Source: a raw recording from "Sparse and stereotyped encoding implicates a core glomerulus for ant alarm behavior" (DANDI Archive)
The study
The authors image odour-evoked calcium signals in the antennal lobe, the first smell centre of the brain, in living clonal raider ants (Ooceraea biroi). They ask how alarm pheromones are represented across glomeruli and how alike this is between individuals. Ants received alarm pheromones, general odorants or paraffin oil (negative control).

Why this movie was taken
It is one of many recordings, from the unilateral alarm pheromone set (ant 3 of 26 April 2022), and was not chosen for what it shows. The worker (clonal line B; ie1-DsRed, ObirOrco-QF2, 15xQUAS-GCaMP6s; 97-104 days into adulthood) expresses GCaMP6s in olfactory sensory neurons, whose axons end in the glomeruli; brighter means higher calcium. 3% 4-methyl-3-heptanol was given from 2.3 to 7.3 s. Right antennal lobe; up lateral, right anterior, though the picture may be rotated or mirrored. 40 volumes at 0.83 per second, 0 to 47.18 s; 0.385 µm pixels. Left: fluorescence, dim planes brightened. Right: largest dF/F among planes against the first two volumes, black 0% or less to white +150%; falls are not shown. Maximum projection of 8 planes (35-140 µm deep), so depth is lost. Sideways shifts were corrected per plane; depth drift and bleaching were not, and movement can cause speckle, patches or bright edges.

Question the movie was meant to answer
Does fluorescence in the antennal lobe change in relation to the odour, and if so where, when and for how long?

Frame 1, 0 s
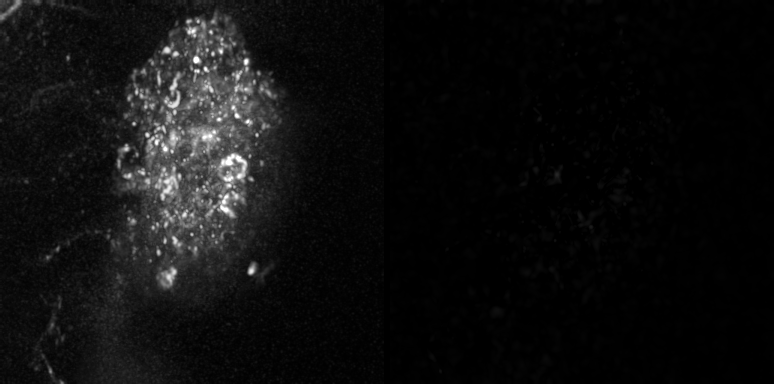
The antennal lobe is at rest, about two seconds before the odour arrives. Olfactory sensory neurons in the antenna send their axons here, and in insects generally those carrying the same odorant receptor converge on the same glomerulus, where they synapse onto projection neurons and local interneurons. Clonal raider ants have roughly 500 glomeruli, reflecting a greatly expanded receptor family. An odour that opens receptor–Orco channels makes the neurons fire, and calcium enters their terminals and brightens GCaMP6s. Because the Orco driver restricts the sensor to these neurons, the movie reports sensory input rather than the lobe's output.

The experiment asks which glomeruli 4-methyl-3-heptanol, an alarm pheromone of this species, recruits: a few dedicated ones or a broad set.

Sensory axon terminals already fill the lobe with fine bright puncta, and a few form rings or curls that probably outline glomerular rims. This uneven brightness mixes sensor amount, terminal density and resting calcium, so it does not show which glomeruli are active. The dF/F map is almost empty, as it must be when this volume helps define the baseline; its faint flecks, mostly in the lower half of the lobe, give a sense of noise, small movements or spontaneous fluctuation.

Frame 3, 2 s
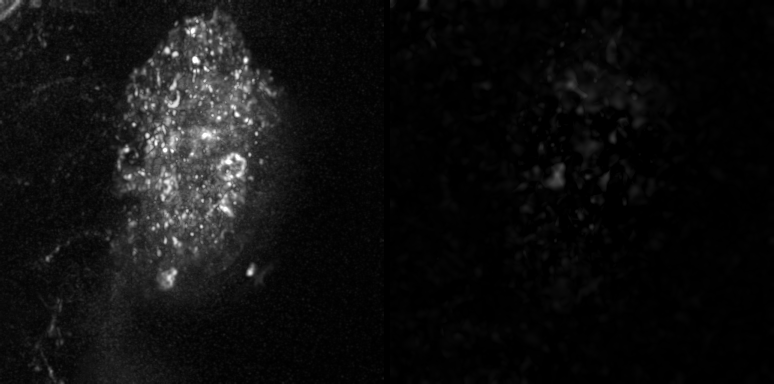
The olfactory sensory axons are at or just past odour onset, and the lobe shows its first faint change but no clear response yet. Weak patches rise above baseline, roughly a tenth to a quarter brighter. Some are diffuse, toward the presumed lateral end of the lobe, and one is compact near its middle.

Odour opening receptor–Orco channels could start a calcium rise in a few terminals this early, if the pheromone has already reached the antenna. Movement is at least as likely: the curled and ring-shaped terminals look slightly different, and fine processes outside the lobe have changed too, as if the tissue had shifted in depth. The compact patch also lies where a fleck appeared at 0 s, before any odour. Finally, this is the first volume not used to define the baseline, so some added difference is expected. A real response should strengthen in the same glomeruli while the odour stays on.

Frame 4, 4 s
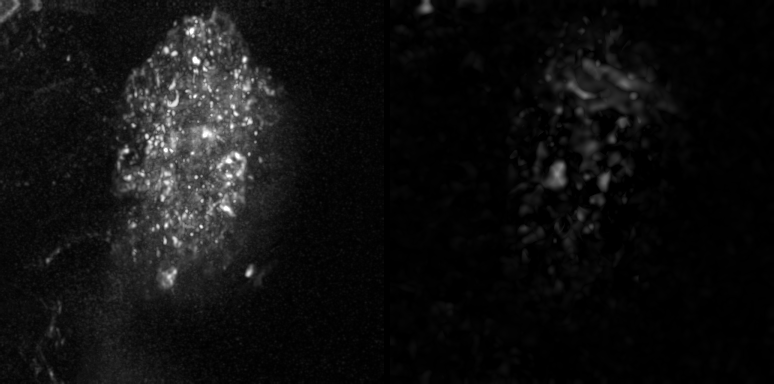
The lobe is probably being displaced in depth, and its sensory terminals give no clear odour response yet, about 1.3 s into the pulse. The compact mid-lobe patch has brightened in place, a second patch across from it has strengthened, and the weak lateral haze has become curved bands. Orco-dependent firing in particular glomeruli could brighten fixed sites like this. However, a structure outside the lobe brightens in the same volume, the large ring of terminals looks less complete, and the fine pattern of terminals has moved further from its starting state.

A second recording of this ant with the same odour argues against the pheromone as the cause. There the same mid-lobe patch was almost fully bright in the volume that began as the odour did, then faded while the odour stayed on. It therefore seems to follow the position of the tissue.

This is also early for calcium in this preparation: later work on the same line and set-up treated the first five volumes as coming before typical responses (PMC11265976).

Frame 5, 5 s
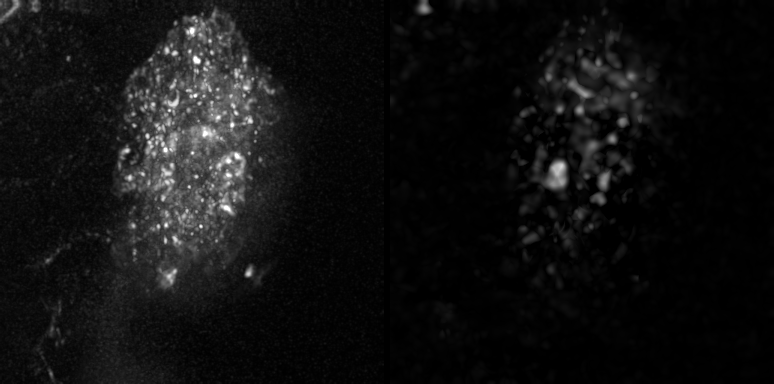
The lobe is still moving away from its starting depth about 2.5 s into the pulse, and nothing yet separates an odour response from that displacement. The mid-lobe patch has risen again, to roughly double its baseline in at least one plane, while keeping its place and its two-part outline, so it may be one glomerulus or two touching ones. Sustained receptor–Orco current and firing could produce this growth. Yet the projected fluorescence at the site hardly changes, as expected if bright terminals are passing from one imaged plane to the next rather than gaining calcium. A stable outline does not help to decide, because one structure entering a plane also keeps its outline.

The patch across from it and its small neighbour rise less. The lateral bands have broken into smaller pieces, many small spots have appeared across the lobe, and the structure outside the lobe is still raised. A rise in so many places at once fits whole-tissue movement better than the sparse input usually seen for this pheromone, which activates only a few of the roughly 500 glomeruli (PMC11265976). The medial end of the lobe remains dark.

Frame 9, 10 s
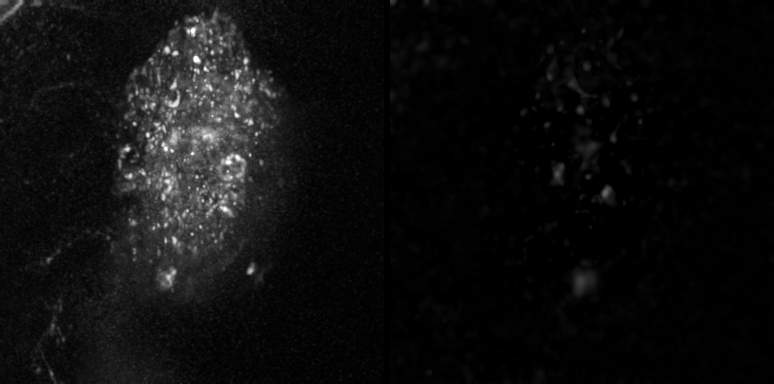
Sensory terminals in a glomerulus at the medial end of the lobe are probably now filling with calcium, about 6 to 7 s after odour onset. A diffuse patch there was near baseline at 7 s, appeared at about 8.5 s, just after the pulse, and was nearly 30% brighter by 10 s, over an area about 8 µm across. A second, smaller site begins to rise beside the large ring of terminals, on its medial side. Both grow while the tissue slips back toward its starting position, so displacement does not explain them easily. In a repeat of the same odour in this ant, the medial patch rose in the same place with the same delay, although movement followed a different course. It did not rise at this time when this ant received another alarm pheromone, 6-methyl-5-hepten-2-one. The delay probably includes the odour's travel to the antenna and slow GCaMP6s, although firing released at odour offset is possible.

The earlier signals behave differently. The mid-lobe patch, lateral bands and scattered spots stayed almost unchanged until about 8 s, then collapsed together within one 1.2 s volume. The structure outside the lobe fell with them and the large ring looks complete again, as expected for displaced tissue returning.

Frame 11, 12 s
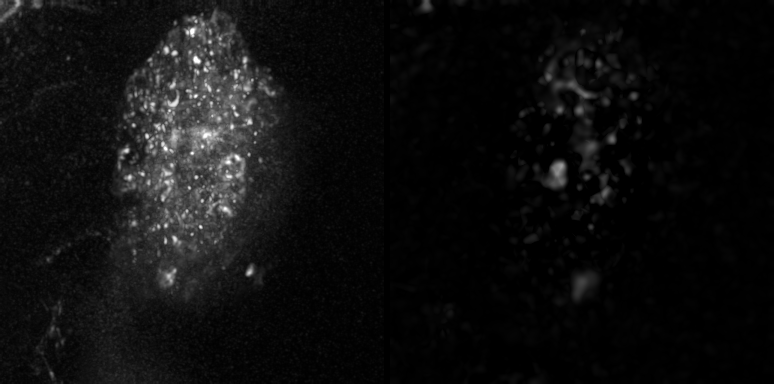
Two sites of sensory terminals now carry what is probably the pheromone response, almost 5 s after the odour ended. The medial patch holds near 30% above baseline, and the smaller site on the medial side of the large ring reaches about 50% by 11–12 s. In later work on this line, responses were measured at their peak over volumes 9 to 14, which includes this moment (PMC11265976). The pair also fits the sparse input expected for this odour. In two other ants given the same pheromone, strong responses lay in matching places, beside the ring and at the medial end, so these may be corresponding glomeruli.

The lobe has shifted again around them. The mid-lobe patch, curved lateral bands and many scattered spots rise together by 12 s, and the structure outside the lobe brightens with them, as it did during the pulse. Separate glomeruli re-firing in step is less likely than tissue returning to its earlier displaced depth. The mid-lobe patch regains its two-part outline for the same reason. The medial patch hardly changes through this swing, which separates its calcium signal from the shared movement.

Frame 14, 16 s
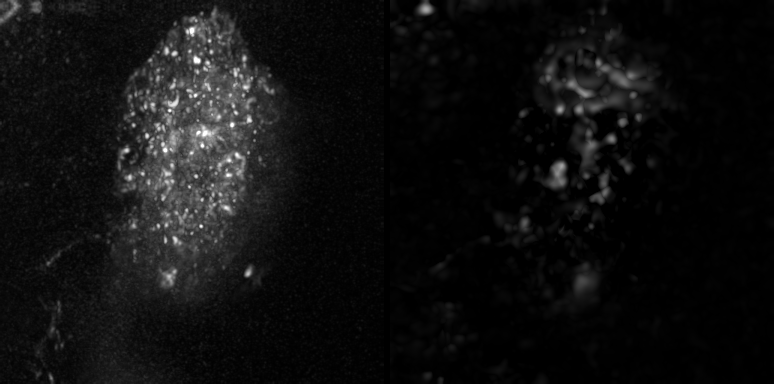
The medial sensory terminals and the site beside the ring are still holding raised calcium, almost 9 s after the odour ended. The medial patch stays compact and near its peak through 16 s, and the smaller site keeps most of its strength. Odour molecules lingering at the receptors, continued firing or slow calcium clearance could each sustain such a plateau. In fly sensory axons most responses fall rapidly once odour ends, but some outlast it (PMC5960692), so a prolonged response is plausible.

The rest of the lobe is probably being displaced further. The curved lateral bands change little until 13 s, then strengthen and spread toward the anterior side by 15 and 16 s. They curve around a rounded area that stays mostly dark, as expected if a glomerulus and its rim had slipped relative to the imaged planes. Structures outside the lobe, including a fine process, brighten in the same volumes, and the large ring of terminals has again become less complete. The two-part mid-lobe patch dips at 13 s and recovers by 15 s without climbing steadily, so it too follows position more than odour.

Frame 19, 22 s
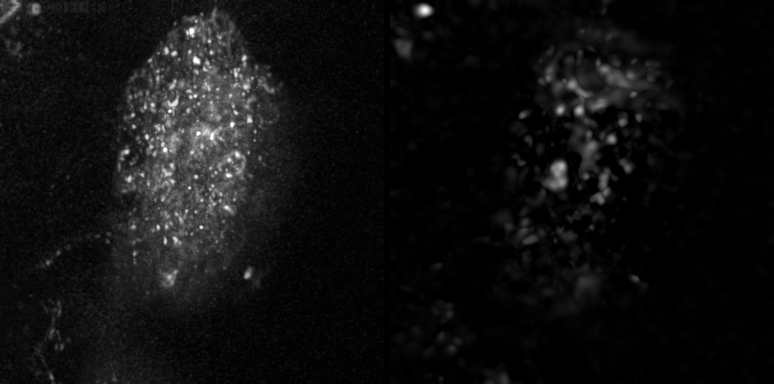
The two probable odour-driven sites are only beginning to decline almost 15 s after the odour ended, while the rest of the lobe settles into its displaced position. The diffuse medial patch holds at about 25–28% until 21 s, then weakens and loses its compact shape by 22 s. The smaller site beside the ring remains around 40%. A rise after the odour arrives followed by slow decay, in a few places only, is what a prolonged calcium response in particular glomeruli should look like, although bleaching or drift may add a little to the fall.

Elsewhere, position still dominates. The two-part mid-lobe patch steps up by 17 s and then holds with a slight decline, while the curved lateral bands keep their layout. Tissue outside the lobe supports displacement: its bright structure stays raised, and another patch near it appears at 21–22 s. Small spots also accumulate along the posterior-medial side of the lobe, as they would if bright puncta had shifted.

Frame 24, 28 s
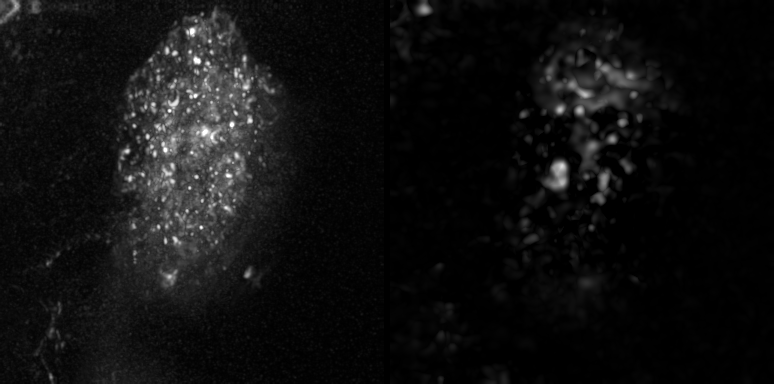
Calcium in the responding terminals is probably clearing, about 21 s after the odour ended. The medial patch falls from about 20% to 15% above baseline, roughly half its peak, and the site beside the ring also weakens. Their gradual decline together, while most of the lobe's dF/F signal stays high, fits the tail of a response. Drift or bleaching could add to the fall.

The lobe otherwise holds its displaced position. The curved lateral bands and most mid-lobe spots keep their layout, and the large ring of terminals still looks incomplete. The two-part mid-lobe patch brightens slightly by 24 s and stays up, while the structure outside the lobe fades gradually. They no longer move together as they did in the earlier jumps, but a tilting or unevenly drifting tissue would separate two distant structures lying in different planes. A late rise without odour is a poor match for an evoked response. Small spots along the presumed posterior-medial side weaken, probably as puncta slip out of the imaged planes.

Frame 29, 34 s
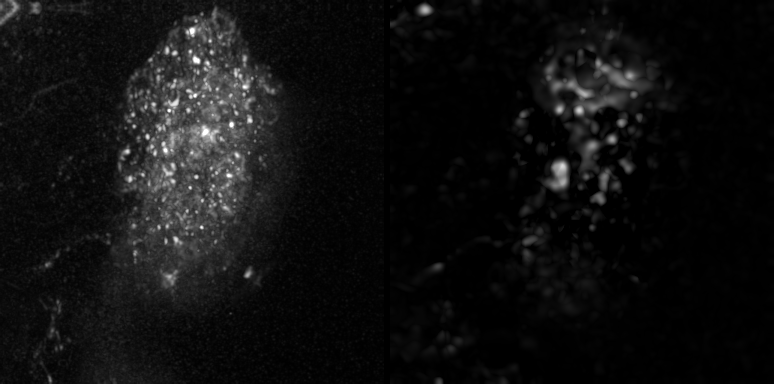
The responding terminals are almost back to rest by 34 s, almost 27 s after the odour ended. The site beside the ring drops to about a tenth above baseline and the medial patch becomes a weak haze with no compact centre. A gradual return toward baseline completes the time course expected of an odour-driven rise; slow clearance of calcium, with some help from drift or bleaching, would produce it.

The rest of the lobe is probably still drifting slowly in depth. The lateral bands and most mid-lobe spots keep their layout. A curled terminal near the centre of the lobe largely disappears by about 30 s, and a fine process outside the posterior side flickers in the dF/F map, though it is present in the fluorescence throughout. The two-part mid-lobe patch dips at 30 s, recovers by 33 s and dims again by 34 s without a lasting trend. Small movements could cause this, while spontaneous firing in one glomerulus remains possible. Unlike the two decaying sites, it persists long after the pulse, which does not resemble an ordinary evoked response.

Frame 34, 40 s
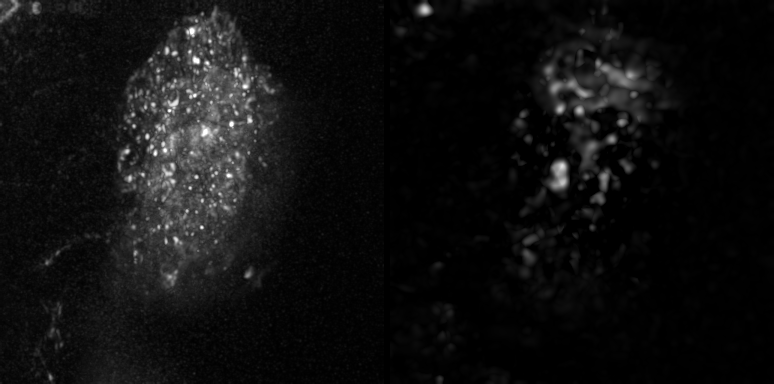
The lobe is nearly still, and its sensory terminals show no convincing new firing by 40 s, almost 33 s after the odour ended. The two sites that responded stay close to baseline: only a thin haze remains at the medial end, and the site beside the ring is quiet. The curved lateral bands and most mid-lobe spots keep their layout and strength, as expected if tissue is resting at a shifted depth.

Small movements continue at the edges. The fine process outside the presumed posterior side still flickers and is faint in the dF/F map at 40 s, as a structure would be when slipping in and out of the imaged planes.

The two-part mid-lobe patch gains slightly by 38–39 s and stays high at 40 s, within the range of its earlier swings. Spontaneous firing in this one glomerulus remains possible, but a site this bright so long after the pulse, without decay, gives no evidence of an odour-locked response there.

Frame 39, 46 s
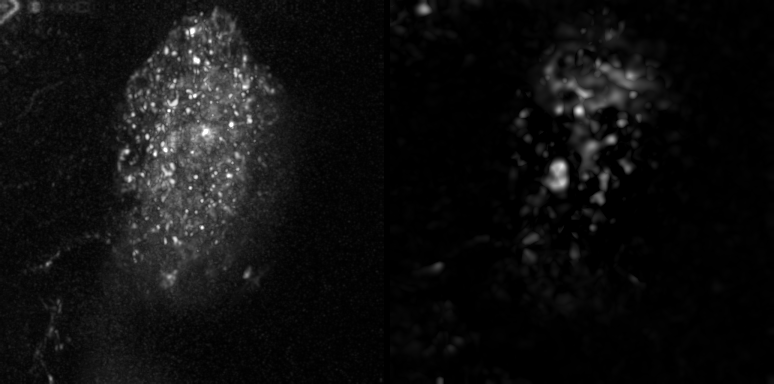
The lobe stays almost still at its shifted depth, and its sensory terminals show no convincing new firing by 46 s, almost 39 s after the odour ended. The medial site and the site beside the ring remain near baseline, so their earlier calcium rise was a transient, unlike the persistent signal in the rest of the lobe. The two-part mid-lobe patch holds its shape and strength, while the curved lateral bands soften slightly in place. The structure outside the lobe also dims, and the fine process beyond the presumed posterior side flickers and is clearer again by 45–46 s, so small movements continue.

The mid-lobe site rose during the pulse, fell after it, then returned without odour and never settled back to baseline. A brief response hidden there is possible, but movement explains its course better. The two transient sites are therefore the best evidence of pheromone input in this recording. The medial one is the firmer, because it lies away from the moving puncta; single planes realigned in depth would test the site beside the ring.

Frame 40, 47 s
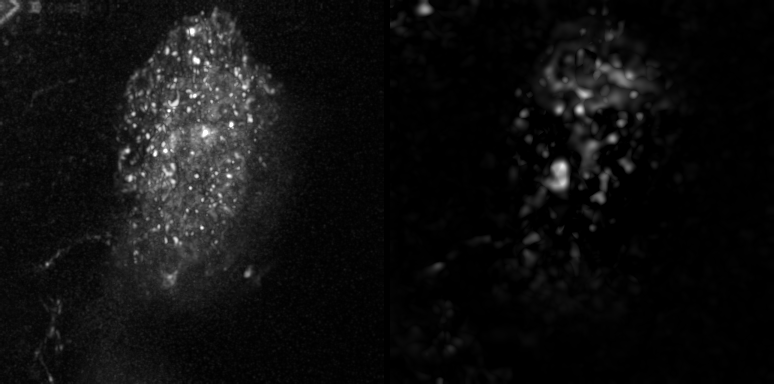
The lobe does not visibly change in the last second, and its sensory terminals end the recording without convincing new firing, about 40 s after the odour stopped. The two-part mid-lobe patch keeps its outline and nearly its full strength, and the curved lateral bands and scattered spots stay in place. The small differences among them are no larger than the flicker between earlier volumes.

A site this bright so long after the pulse most simply means that terminals still sit at a different depth from the two volumes that set the baseline. Lasting calcium in one glomerulus is possible but would be unusual for a 5 s odour pulse. The movie therefore ends with displaced tissue as the likeliest cause of most of the remaining signal. The sites that probably did respond to the pheromone, at the medial end and beside the ring, are now back near baseline.

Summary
Olfactory sensory neurons carry odour signals from the antenna into glomeruli. When an odour opens receptor–Orco channels, they fire and calcium entering their terminals brightens GCaMP6s, so this movie reports sensory input to the lobe. At 0 s the terminals were at rest. During the pulse (2.3–7.3 s), a two-part mid-lobe site roughly doubled by 5 s, with weaker rises across from it and in lateral bands. These collapsed together by 10 s and returned together by 12 s without odour. A structure outside the lobe followed the same swings, so tissue displacement probably caused them. A diffuse medial patch behaved differently: dark until 7 s, it appeared at about 8.5 s, rose to about 30% by 10–12 s, stayed near that level to about 20 s and was near baseline by 34 s. A smaller site beside the large ring of terminals followed a similar course, peaking near 50% at 11–12 s. The lateral bands and mid-lobe site persisted to 47 s, while the ring was progressively lost, as expected if the lobe settled at another depth.

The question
Yes, probably in two places, and late. Fluorescence rises at the medial end of the lobe and at a small site on the medial side of the ring. Both begin at about 8–10 s, some 6 to 7 s after nominal onset, peak at about 11–16 s, and decay to near baseline by about 34 s. The medial rise is the firmer: it recurred with the same place, delay and decay when this ant received the same odour again, and was absent at that time with 6-methyl-5-hepten-2-one. The site beside the ring lies among moving puncta and is probable. Two other ants given this pheromone brightened in matching places, and sparse responses to it are known (PMC11265976). The larger, earlier rise across the lobe is not good evidence of odour input, because in the repeat the mid-lobe patch was bright as the odour began and faded during it. Weak responses hidden by movement, and decreases, which the map does not show, are not excluded.

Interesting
1. The displacement came about 5 s before the calcium rise at the responding sites, and in the repeat it began in the volume that started as the odour did. The ant's sensing of the pheromone is therefore an unlikely trigger; a change in airflow, breathing, gut or muscle movement, or chance could do it. Confidence is moderate. Filming the body during paraffin oil trials would test it.

2. The medial response starts just after the pulse and outlasts it by more than 20 s. Slow arrival or lingering of odour at the antenna, prolonged firing, slow calcium clearance, or release from inhibition at odour offset could explain this. Confidence that it is a calcium response is high, and low for the cause of its timing. Measuring the vapour at the antenna and varying pulse length would separate these.

3. Some sensory terminals form rings and curls, and the lateral bands curve around a dark, rounded area. Axons may be concentrated at glomerular rims, leaving the cores to other neurons. Confidence is moderate for the shapes and low for the arrangement. Fixed-tissue imaging with synaptic and projection-neuron labels would test it.

